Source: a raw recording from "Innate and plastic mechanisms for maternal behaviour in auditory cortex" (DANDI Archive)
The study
The authors image calcium in excitatory or inhibitory neurons of the auditory cortex of female mice while playing pure tones, pup distress calls and calls morphed to be faster or slower. They ask how much of the cortex's sensitivity to pup calls is innate, and how experience with pups and oxytocin shape it.

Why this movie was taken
It is one of many recordings, from mothers, naive virgins and co-housed virgins. NV36 (C57BL/6) was a virgin female co-housed with a mother and litter, tested for pup retrieval every 12 h and imaged at baseline, first retrieval, +24 h and +48 h. This is the +24 h session, with pure tones in half-octave steps; tone times are not stored. In vivo two-photon imaging, one grey panel: a calcium indicator (type not recorded) in excitatory neurons, brighter as calcium rises with firing. The clip is 59.14 s (232 frames, about 0.26 s apart), from raw frames 171-404 of 1450, so it starts partway through. Each frame is a running mean of 3 (0.8 s), lightly smoothed, which blurs fast events. Motion and bleaching are uncorrected. Contrast is fixed within the clip but set separately for each movie; orientation may be rotated or mirrored; scale unknown.

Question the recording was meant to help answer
Do excitatory neurons in this field change their calcium signal while tones are played, and which ones?

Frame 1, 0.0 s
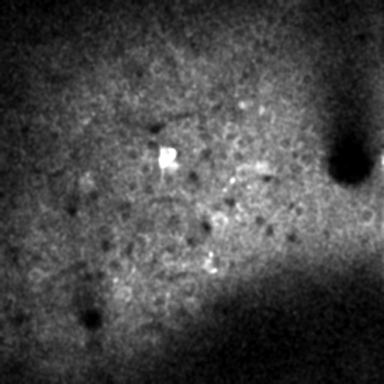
Excitatory neurons of the auditory cortex, probably in layer 2/3, form the circuit here. Sound-driven input arriving from the thalamus and from other cortical cells depolarises them, spikes open voltage-gated calcium channels, and the indicator in the cytoplasm brightens, then fades over about a second as calcium is pumped out. Each cell usually favours some tone frequencies, but in layer 2/3 of mouse auditory cortex neighbours often differ in the tone they prefer [PMC7269667], and many cells answer only on some trials. Half-octave tones probe that tuning in a virgin a day after her first pup retrieval, when pup experience and oxytocin may have altered the circuit.

At this moment most cells look quiet or only weakly loaded: faint rings of cytoplasm surround nuclei that exclude indicator, set in a diffuse glow of dendrites and axons. Small dark gaps are probably unlabelled cells or capillaries, while the large dark areas are probably blood vessels absorbing light above or within the tissue. One soma is intensely bright and sends out a thin process. Its signal exceeds the display range, so whether its nucleus excludes indicator cannot be judged; it could be firing, or simply hold much indicator. A few rings and small puncta are also bright. One frame cannot separate activity from resting expression, so only later changes will identify responding cells.

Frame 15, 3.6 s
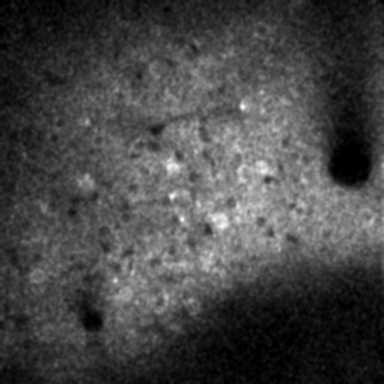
Individual excitatory neurons fire and recover at different times here, with no shared population response. The intensely bright soma loses half its signal within about 0.8 s and is nearly at background by 2.3–3 s, while a smaller bright cell touching it persists. That decay fits calcium being pumped out after a burst, so the cell was active rather than permanently overloaded with indicator; its clipped signal at the start is what hid its nucleus. A row of bright puncta, probably dendrite segments or boutons, fades over the same second.

As that cell recovers, a neuron farther across the field, beyond the thin dark vessel, brightens around 1.3–1.8 s together with processes radiating from its soma. The dendrites peak first, near 1.5 s, and are gone by 2.6 s, while the soma peaks near 1.8 s and fades more slowly. Spikes invading its dendrites would explain the arbor. By 3.6 s, a partial ring and a punctum brighten below the first cell, but the tissue is being displaced at that moment, so refocusing explains them at least as well as firing. Without tone times, evoked and spontaneous firing cannot be separated.

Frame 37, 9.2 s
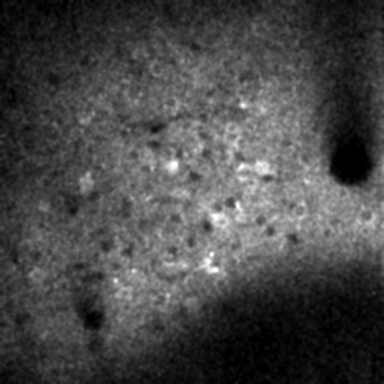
The network is quieter now: no soma fires a transient as large as the earlier two, and there is no shared rise across the field. The partial ring and punctum seen at 3.6 s are gone by 4.6 s, just as the tissue moves back to its usual position, so that cell was probably only brought into focus.

The few brightest somata, including the compact one nearest the centre, the adjacent pair and the ring-shaped cell below them, stay bright for more than five seconds. Calcium from a single burst should have been cleared by then, so this is probably high resting indicator or continued firing rather than a response to one tone.

Small puncta near the lower vessel shadow brighten by 4.6 s and weaken around 6.4 s, then rise again from 8.7 s to a peak at 9.2 s. The tissue is at its stillest from about 6 s on, so this last rise is more likely calcium entering dendrites or boutons than a change of focus. The earlier flicker, which followed a displacement, is less certain. A punctum higher up also dims and returns.

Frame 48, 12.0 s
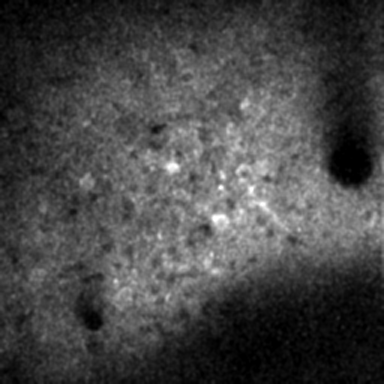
A neurite fires a calcium transient here while no soma in view brightens with it. Between 10.2 and 10.8 s a straight process below the adjacent pair lights up along its length, together with a punctum near its upper end and two more to one side. It stays strong to 11.5 s and is fading by 12.0 s. Dark cell-sized gaps beside it hold their places as it appears, so a real calcium rise is more likely than tissue drifting into focus. It is probably a dendrite filled by back-propagating spikes or a local dendritic spike, its parent soma lying above or below the plane. The puncta may be other branches of that cell crossing the plane. The 0.8 s averaging hides any direction of spread.

The ring-shaped soma stays bright throughout, which again suggests high resting indicator or sustained firing. By 12.0 s one of the pair and the puncta near the lower vessel shadow dim, but nearby gaps blur too, so a focus shift may contribute.

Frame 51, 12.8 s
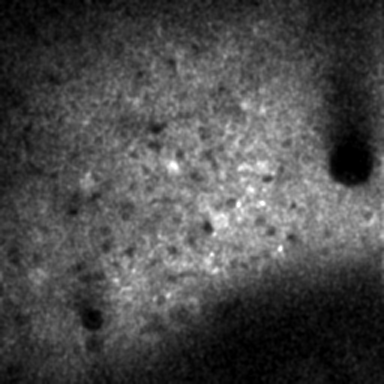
The tissue moves slightly through the focal plane here, so most changes cannot be read as firing. The straight neurite breaks up within about 0.3 s, leaving one bright spot that persists to 12.8 s. Calcium clearance could contribute, but many unrelated structures change with it: dark cell-sized gaps sharpen or appear, and the left cell of the adjacent pair goes from a closed ring to an arc. The ring-shaped soma below them becomes a broader, more even disc, as expected if the plane now cuts its cytoplasm at a different depth. I therefore trust the neurite's earlier rise more than its fade as a measure of calcium.

By 12.8 s, new puncta brighten, one above that soma and one at the edge of the broad lower vessel shadow. They may be dendrite segments or boutons taking up calcium, or processes entering focus. The compact soma nearest the centre stays bright, again favouring high resting signal or sustained firing. No soma shows a clear new transient.

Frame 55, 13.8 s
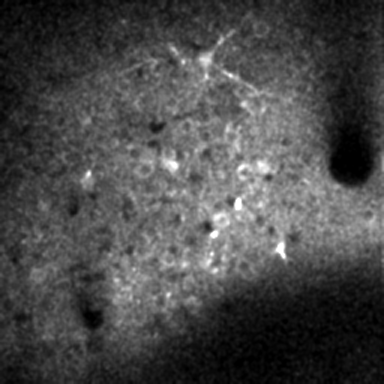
A neuron beyond the thin dark vessel appears to fire, lighting its soma and several radiating dendrites. One dendrite is faint at 13.3 s and clear by 13.6 s, while the soma becomes bright only at 13.8 s. Thin dendrites can show calcium sooner because they have more membrane per volume; cultured hippocampal pyramidal cells show the same dendrite-first rise [PMC9795003]. Averaging keeps the exact lag uncertain. It is probably the same cell that lit up at 1.3–1.8 s, so this may be a second burst.

The plane has also just shifted: the disc-like soma below the adjacent pair becomes a ring again, and fainter rings sharpen elsewhere. Return to the earlier depth could therefore contribute to the arbor's reappearance.

Several other sites take up calcium at nearly the same time. Between 12.8 and 13.3 s, compact bodies above and below that ring and at the edge of the broad lower vessel shadow brighten strongly and stay bright, and a spot on a soma on the far side of the compact cell rises with them. The body at the vessel edge gains a tapered process, so it is probably a small soma or thick dendrite rather than a bouton. Their near-coincidence with the radiating neuron is the closest thing so far to a joint response, though it still involves only a few sites and a shared focus change may help.

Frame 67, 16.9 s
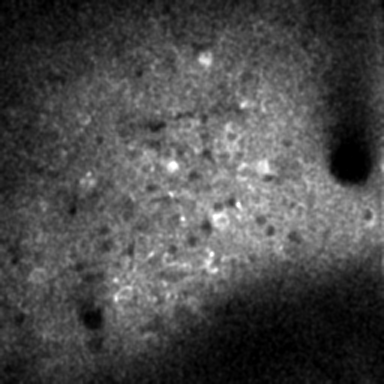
Several excitatory processes finish calcium transients here at different rates. The three compact bodies that brightened together by 13.3 s decline: the one below the ring-shaped soma is nearly gone by 14.8 s and the one at the edge of the broad lower vessel shadow by 15.9 s, while the one above the ring shrinks to a lasting spot. Their shared rise and graded fade, beside a ring that stays bright, now favour calcium entry and clearance over focus change alone. They may be branches of one neuron crossing the plane, or separate cells driven together.

The radiating neuron's soma peaks at 14.3 s, after its dendrites, which are nearly dark by 14.8 s; the soma dims to about two thirds by 15.4 s. It recovers by 16.4 s almost to its first height, but its dendrites reach only about a third of theirs, probably a weaker second burst riding on calcium left from the first. Meanwhile a branched process beyond it lights at 14.6 s, peaks near 15.1 s and is gone by 16.9 s, probably another dendrite.

By 16.4–16.9 s, a ring near the small lower vessel and fine neurites appear as dark gaps sharpen, so refocusing may explain them.

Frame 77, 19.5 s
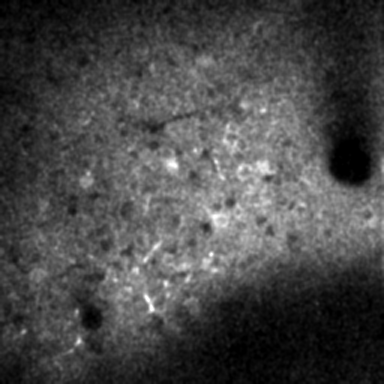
Two sets of excitatory processes fire in turn here, with no clear new soma transient beside them. A thick, beaded neurite between the compact soma and the adjacent pair starts to brighten at its lower end at 18.2 s and is intense along its length at 18.7–18.9 s. Puncta beside it, against the compact soma and above the ring-shaped cell light with it; by 19.5 s the neurite is faint and most puncta are gone. This shared rise and fall fits calcium entering branches of one out-of-plane neuron, perhaps through back-propagating spikes, though several co-driven cells could look the same.

As these fade, a second scattered set lights near the lower vessel: a short process, faint at 18.9 s, a diagonal neurite already faintly visible at 16.9 s, and a branched process beyond the small vessel. Their spread suggests another arbor or several cells. Small focus shifts continue, but the ring-shaped soma stays bright.

The radiating neuron's soma has fallen to a little over half of its 16.4 s level by 18.2 s and still shows a remnant at 19.5 s, consistent with slow calcium clearance after its weaker burst.

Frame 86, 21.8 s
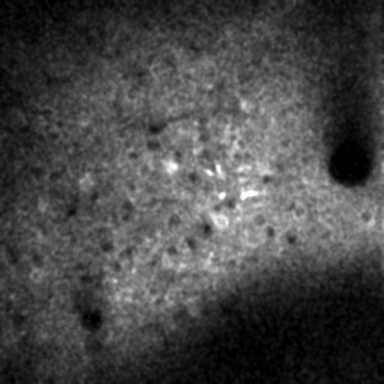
The excitatory network briefly falls quiet, then a new set of processes takes up calcium. The scattered set near the lower vessel clears quickly: the diagonal neurite and short process are faint at 20.0 s and essentially gone by 20.2 s. Nearby somata keep their outlines as this happens, so it is probably calcium clearance after a brief burst.

Between 21.0 and 21.5 s, four bodies brighten together and stay bright at 21.8 s: a thick process below the adjacent pair, a punctum above the ring-shaped soma, and two short segments between the compact soma and the pair. One segment lies on the neurite that fired at 18.7 s, so that cell may contribute, but the set as a whole matches neither the 18.7 s nor the 10.8 s event. A different out-of-plane neuron, or several co-driven cells, is therefore more likely than one arbor firing again and again.

The pair's outlines smear by 21.8 s, so tissue motion may shape these bodies later on, but they begin to rise before the main displacement. The ring-shaped soma stays bright throughout, with no clear burst.

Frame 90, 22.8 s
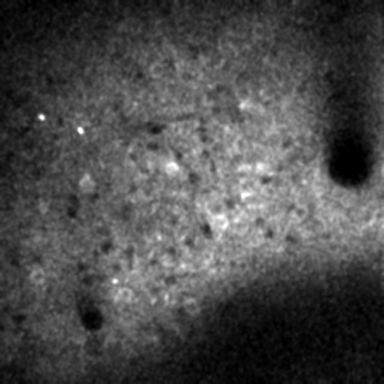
The group that fired at 21.5 s is now clearing calcium while a separate, distant pair of processes takes it up. The two short segments and the punctum above the ring-shaped soma weaken together by 22.3 s and are essentially gone by 22.5 s, whereas the thick process below the adjacent pair fades more slowly and is still visible at 22.8 s. If all are branches of one neuron, the thick one may clear more slowly because it has less membrane per volume; it could equally belong to another cell.

On the far side of the compact soma from the large vessel shadow, two compact puncta appear faintly at 22.3 s and brighten together to 22.8 s. They are probably dendrites crossing the plane, or boutons, of one neuron, though two co-driven cells would look the same. Averaging could stretch an abrupt onset into this gradual rise.

The ring-shaped soma fills in and a dark slit emerges beside the fading segments, so a focus shift may contribute to the fades.

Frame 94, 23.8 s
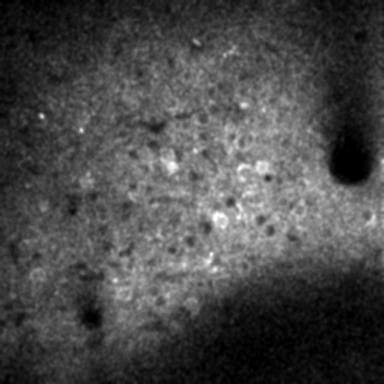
The two distant puncta now clear their calcium together: they stay bright to 23.3 s, then weaken by 23.6 s and are small and faint by 23.8 s. Their matched rise and fall over roughly 1.5 s fits one brief burst in a single neuron whose processes cross the plane twice, though two co-driven cells remain possible. The thick process below the adjacent pair also finishes fading by about 23.3 s.

Meanwhile, a short segment and a branched process far beyond the thin dark vessel emerge faintly at 23.3 s and are clear by 23.6 s. A neurite bordering the broad lower vessel shadow strengthens from 23.0 s. These are probably dendrites taking up calcium, but the tissue is also returning to focus: the adjacent pair resolves into an arc and a rounded soma, the ring-shaped soma sharpens, and dark gaps become crisper. Refocusing better explains the clearer somata, including a dimmer cell touching the compact one, than firing does.

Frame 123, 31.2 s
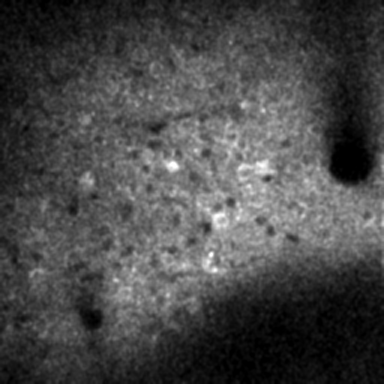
Sparse, unsynchronised firing continues, and one neuron gives the cleanest soma transient of the clip so far. By 25.1 s the earlier far segment and branched process are gone, while long, straight processes light up beyond the compact soma, alongside and past the thin dark vessel. They are probably dendrites filled with calcium by spikes in an out-of-plane cell, and have cleared by 26.4 s.

Just after they appear, a soma bordering the broad lower vessel shadow turns from invisible to a bright ring, its cytoplasm loaded around a darker nucleus. It is absent at 25.1 s, clear by 25.3 s, brightest at 25.9 s, down to about half by 26.4 s and nearly gone by 27.6 s. The tissue barely moves during this rise and the signal falls smoothly, so a brief burst followed by calcium clearance is far more likely than drift.

Two puncta beyond the thin dark vessel flash as that soma peaks, at 25.9–26.4 s, and two neighbouring puncta beside that vessel are bright at 28.7–29.2 s, weaker at 30.0 s and gone by 31.2 s. Each pair may be branches of one neuron. The compact and ring-shaped somata have stayed bright for about 30 s, favouring high resting signal over tone responses.

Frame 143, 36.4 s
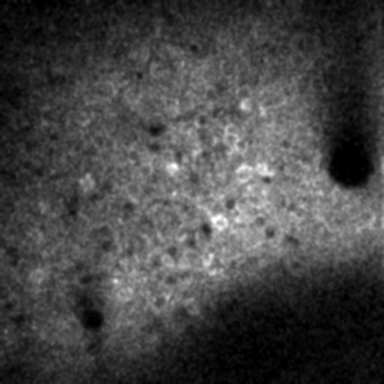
The excitatory network is mostly quiet here: the brightest somata show no clear new burst, and there is no shared rise across the field. Three brief local events stand out. At 32.3–32.8 s long, thin, branching processes light faintly beyond the small lower vessel, probably dendrites or axons of an out-of-plane cell. At 33.0–33.3 s a diagonal row of puncta beside that vessel lights up and has largely faded by 33.8 s, probably calcium in a dendrite or a string of boutons crossing the plane. A faint ring-shaped soma then appears beside the large vessel's upper shadow, rising from about 33.3 s, peaking at 34.6 s and nearly gone by 35.8 s. The tissue stays laterally still over those two seconds, so a weak burst is the better reading, though a slight shift in depth cannot be excluded.

By 36.4 s the plane has moved: several faint rings of cytoplasm emerge together below and above the ring-shaped soma, while some dark gaps blur and the puncta below it, bright until 35.6 s, weaken. A process leading toward that soma also becomes clearer. Such simultaneous changes in unrelated cells favour refocusing over a population response or calcium clearance.

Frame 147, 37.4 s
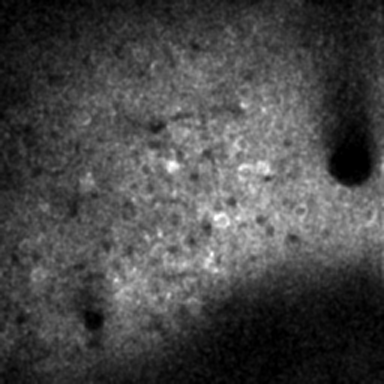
The plane moves back through the excitatory neurons here, and this explains most changes better than firing does. The faint rings of cytoplasm below the ring-shaped soma lose their outlines by 37.1–37.4 s. The process leading into that soma fades over the same second, while the soma itself stays bright and its dark nucleus widens, as expected if the plane now cuts nearer the middle of the cell. The adjacent pair blurs together at 36.9 s and separates into two cells again by 37.4 s. A curved dark line, probably a capillary, also appears and then weakens, and calcium cannot account for that.

Between the ring-shaped soma and the large vessel, a thin ring around a dark nucleus emerges at 37.1 s and is clear at 37.4 s. It is probably a quiet neuron entering focus, though a small response is possible. Puncta below the ring-shaped soma sharpen again, supporting a depth change as the cause of their earlier weakening. No soma shows a convincing burst.

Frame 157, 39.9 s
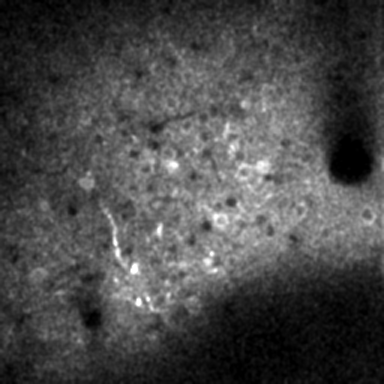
A set of excitatory processes takes up calcium in the most extensive neurite event so far, after more than a second of near quiet. A short diagonal neurite near the small lower vessel begins to brighten at 39.2 s and is clear by 39.4 s. By 39.9 s a long, beaded process beyond it is bright along its length, ending in a compact body. Another compact body beside the diagonal neurite and an elongated one toward the ring-shaped soma brighten too.

Part of this set has fired before: the short neurite lies on the short process that lit at 19.5 s, and a branch beyond the small vessel brightens weakly again, whereas the beaded process was dark then. One out-of-plane neuron could be firing again more strongly, or two overlapping arbors could be active. The processes are probably dendrites filled by back-propagating spikes or local dendritic spikes; no large soma lights with them. The short neurite's earlier start suggests separate cells or a growing burst, but averaging makes the order uncertain.

The plane also shifts slightly: one of the adjacent pair resolves into a ring, and a distant ring sharpens. Yet the ring-shaped soma and many dark gaps hold steady, so refocusing alone is unlikely to produce such a large rise.

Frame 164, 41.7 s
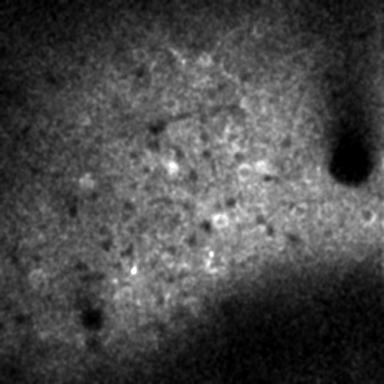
The excitatory processes that fired at 39.9 s now clear their calcium, and another arbor takes it up as they finish. The long beaded neurite stays bright to 40.5 s, is broken and faint by 41.0 s and is essentially gone by 41.5 s. The elongated body toward the ring-shaped soma also fades by 41.0 s, while the compact body at the neurite's end shrinks but remains bright at 41.7 s. Slower clearance from a thicker process could explain that, or it may belong to another cell. The steep drop may be partly a depth change: at 41.0 s the adjacent pair blurs, and the curved dark line and a ring near the small lower vessel emerge.

Beyond the thin dark vessel, radiating processes begin to brighten at 41.5 s and are clear around a modestly bright soma by 41.7 s. This is probably the same radiating neuron starting another burst, though refocusing may help reveal its thin dendrites.

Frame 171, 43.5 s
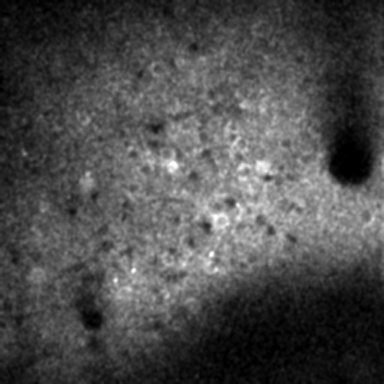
The radiating neuron finishes its burst, and no other soma clearly fires as it recovers. Its dendrites are still clear at 42.0 s, weaken by 42.2 s and are essentially gone by 42.5 s, while its soma is then still about two thirds of its peak and fades by 43.0 s. Faster clearance from thin dendrites would explain that order, though a nearby ring and dark gap emerging by 43.3 s suggest a depth change contributes. The compact body left over from the beaded neurite goes on dimming to about half over the same period, as expected for a thicker process clearing slowly.

A ring-shaped soma bordering the broad lower vessel shadow is visible at 42.2–42.5 s and weak again by 43.0 s. It lies well to one side of the cell that fired near 26 s, which stays dark, and its brightness changes no more than it has at other times, so it is probably a quiet neuron passing through focus. Two puncta near the end of the thin dark vessel strengthen slightly over the same half second, again within their usual fluctuation.

The left cell of the adjacent pair breaks from a ring into bars by 42.5 s, more likely motion than firing. The ring-shaped soma stays bright.

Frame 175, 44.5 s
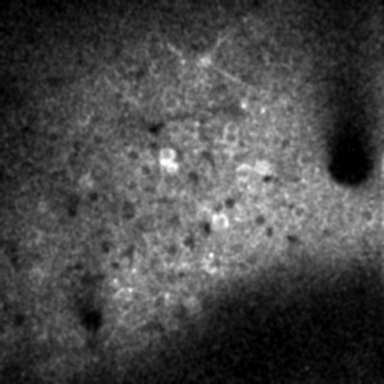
The cell touching the compact soma fires its largest burst since the start of the clip. It is a faint ring at 43.5 s, begins to brighten at 43.8 s, and by 44.0 s its cytoplasm is intense around a dimmer nucleus, staying so to 44.5 s. The tissue is moving as this happens, but its ring was already in the plane, and equal displacements at 12.3 and 36.4 s left it dim, so calcium entry explains the rise better than refocusing. It is probably the same neuron that was recovering from a burst at the start. Its visible nucleus supports the view that it is a healthy cell with intermittent firing. The compact soma beside it changes much less, so these neighbours do not share the response.

At 44.5 s the radiating neuron's soma and at least three dendrites become clear, little of which could be seen at 44.3 s, about 2.5 s after its previous burst. This is probably another burst. Yet an elongated ring above the adjacent pair, the thin dark vessel and rings near the lower vessel sharpen too, so refocusing probably helps reveal the arbor.

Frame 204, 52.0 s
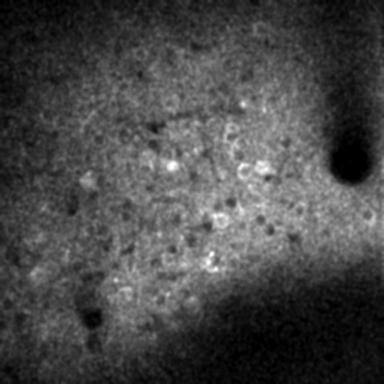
The neuron touching the compact soma recovers from its burst while another cell in the circuit takes up calcium twice. That neuron has faded to a weak ring by 45.8 s and stays faint to 52.0 s, while the compact soma stays bright, so the two do not share the response. The radiating neuron loses most of its dendritic signal by 45.8 s, but its soma is at about half its peak at 47.1 s, still visible at about a third at 48.1 s, and flickers up slightly near 49.7 s before fading by 50.7 s. This again suggests that thin dendrites clear calcium faster.

Beside the elongated ring above the adjacent pair, a cell-sized patch brightens by 45.8 s and peaks near 46.3 s, weakens by 47.6 s, is bright again from 48.9 to 50.4 s at the same spot and has faded by 52.0 s. The ring remains recognisable throughout, which favours two bursts in a neighbouring cell or its dendrites over refocusing alone. Without tone times, the repeat cannot be called tone-evoked.

At 48.9–49.4 s a faint ring-shaped soma appears near the far edge of the field, and the two puncta that flashed near 22.8 s light together again at the same places; one lasts to 50.7 s. Firing as a pair twice makes branches of one neuron the better explanation.

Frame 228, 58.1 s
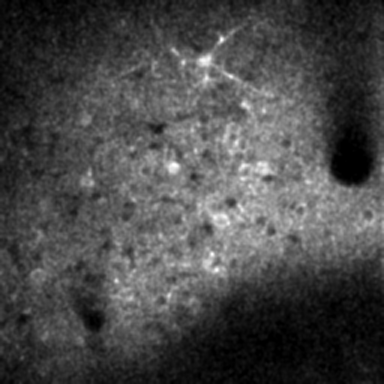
The radiating neuron beyond the thin dark vessel fires a burst as strong as that at 13.8 s, its first large one in about 13 s. No arbor can be made out at 57.1 s, but by 58.1 s the soma and at least four dendrites are bright, some far from the cell body. Spikes probably invade the dendrites and open calcium channels there; gaps along them suggest branches leaving the plane. The adjacent pair blurs at the same moment, so a depth change may help reveal the arbor, but a rise this strong in one cell favours firing. Its somatic peaks have come at irregular intervals of about 2 to 26 s, making it a good candidate to test against the missing tone times.

Another neuron fires just before it. A soma beside the small lower vessel lights as a ring at 56.3 s, peaks at 56.8 s and has faded by 57.6 s, with the tissue fairly steady. Over the same second one side of the ring-shaped soma brightens strongly and then dims by 58.1 s, perhaps a process or second cell lying against it. A punctum at the field's far edge brightens at 54.0 s, weakens at 55.0 s and returns at 56.1 s, probably repeated calcium entry in a dendrite or bouton. The compact soma and the rest of the ring stay bright, again favouring high resting signal.

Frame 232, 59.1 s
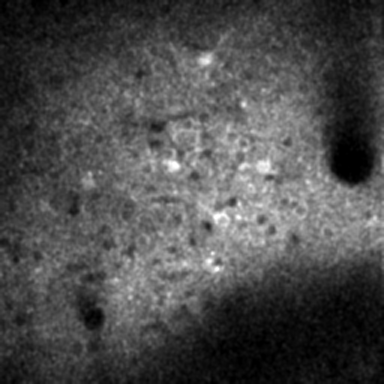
The radiating neuron now clears calcium from its dendrites before its soma. The arbor is still full at 58.4 s, but by 58.6 s the most distant process has gone and the outer parts of the main dendrites are weak. By 59.1 s the dendrites retain about a quarter of their peak signal, while the soma retains nearly three quarters. The near and far dendrites lose signal almost in parallel, so the clear contrast is between dendrites and soma. The order repeats the earlier bursts and fits faster extrusion from thin branches, which have more membrane per volume.

The plane also moves, so some of the dendritic loss is probably optical: the thin dark vessel and the curved dark line sharpen, small rings replace the elongated one above the adjacent pair, and pale outlines emerge near the compact soma. These changes do not look like firing.

No field-wide response appeared in this clip; the nearest was the handful of sites that lit together near 13.3–14.0 s. The radiating neuron, the cell touching the compact soma and the soma that lit near 26 s are the best responders, but only the missing tone times could show whether sound drove them.

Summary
Excitatory neurons of auditory cortex turn synaptic input into spikes. Spikes open calcium channels in soma and dendrites, the indicator brightens, and pumps then clear the calcium. In this movie firing was sparse and mostly unsynchronised; the nearest to a joint event was the handful of sites that lit together at about 13.3–14.0 s. The neuron touching the compact soma was bright at 0.0 s, had nearly recovered by 2.3–3 s and fired again at 44.0–44.5 s. A neuron with radiating dendrites peaked at the soma at about 1.8, 14.3, 16.4, 42.0, 45.1 and 58.4 s, its dendrites fading before its soma. A soma bordering the broad lower vessel shadow fired once, peaking at 25.9 s, and another beside the small lower vessel lit at 56.3–57.1 s. Groups of neurites also took up calcium without a matching soma in view, notably at 10.8, 18.7, 19.5, 21.5 and 39.9 s. The compact and ring-shaped somata stayed bright throughout, and both are bright again in the same field a day later, so this is probably high resting indicator signal. Repeated small depth shifts revealed and hid cells, so some fainter changes are probably not firing.

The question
This movie answers the question partly. Some excitatory neurons clearly changed their calcium signal during the tone session. The strongest cases are the soma bordering the broad lower vessel shadow (25.3–27 s), which rose from a flat baseline while the tissue was still, and the cell touching the compact soma (0.0–3 s and 43.5–45.8 s), whose ring was already in the plane before its second rise. The radiating neuron is next (largest at 13.3–16.9 and 57.6–59.1 s), although depth shifts may exaggerate its arbor. The soma beside the small lower vessel (56.3–57.1 s), a cell beside the elongated ring (46.3 and 49.4 s) and a faint soma beside the large vessel (34.6 s) are weaker candidates. Most visible somata showed no convincing transient. None of the three strongest cells lights comparably in the one-minute clip of this field a day later, but depth may differ and a minute is short. The movie cannot show whether tones caused any response, which frequencies cells preferred, or whether pup experience mattered, because tone times are missing.

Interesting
First, the radiating neuron twice lit again after about 2–3 s (14.3 then 16.4 s; 42.0 then 45.1 s). This could reflect a slow excitable state or the stimulus schedule. Confidence is low, because there are only two pairs and focus shifted around the second. Motion-corrected analysis of all 1450 frames, aligned to tone times and compared with silence, would test it.

Second, neurites lit along their length without a visible parent soma, and some returned: part of the 19.5 s set lit again at 39.4–39.9 s, and two distant puncta fired together at both 23.0 and 49.9 s. They could carry local dendritic spikes or back-propagating spikes from out-of-plane cells. I am fairly sure of the calcium rises and of the repeats, but not of their origin. Fast multi-plane imaging with sparse labelling could trace them to their somata.

Third, the radiating neuron's dendrites dimmed before its soma in each clear burst. At 59.1 s they kept about a quarter of their peak while the soma kept nearly three quarters. Thin branches may clear calcium faster. I am fairly sure of the order, less of the cause, since depth shifts contribute to some bursts. Volumetric imaging with a calcium-insensitive second label would separate clearance from movement.

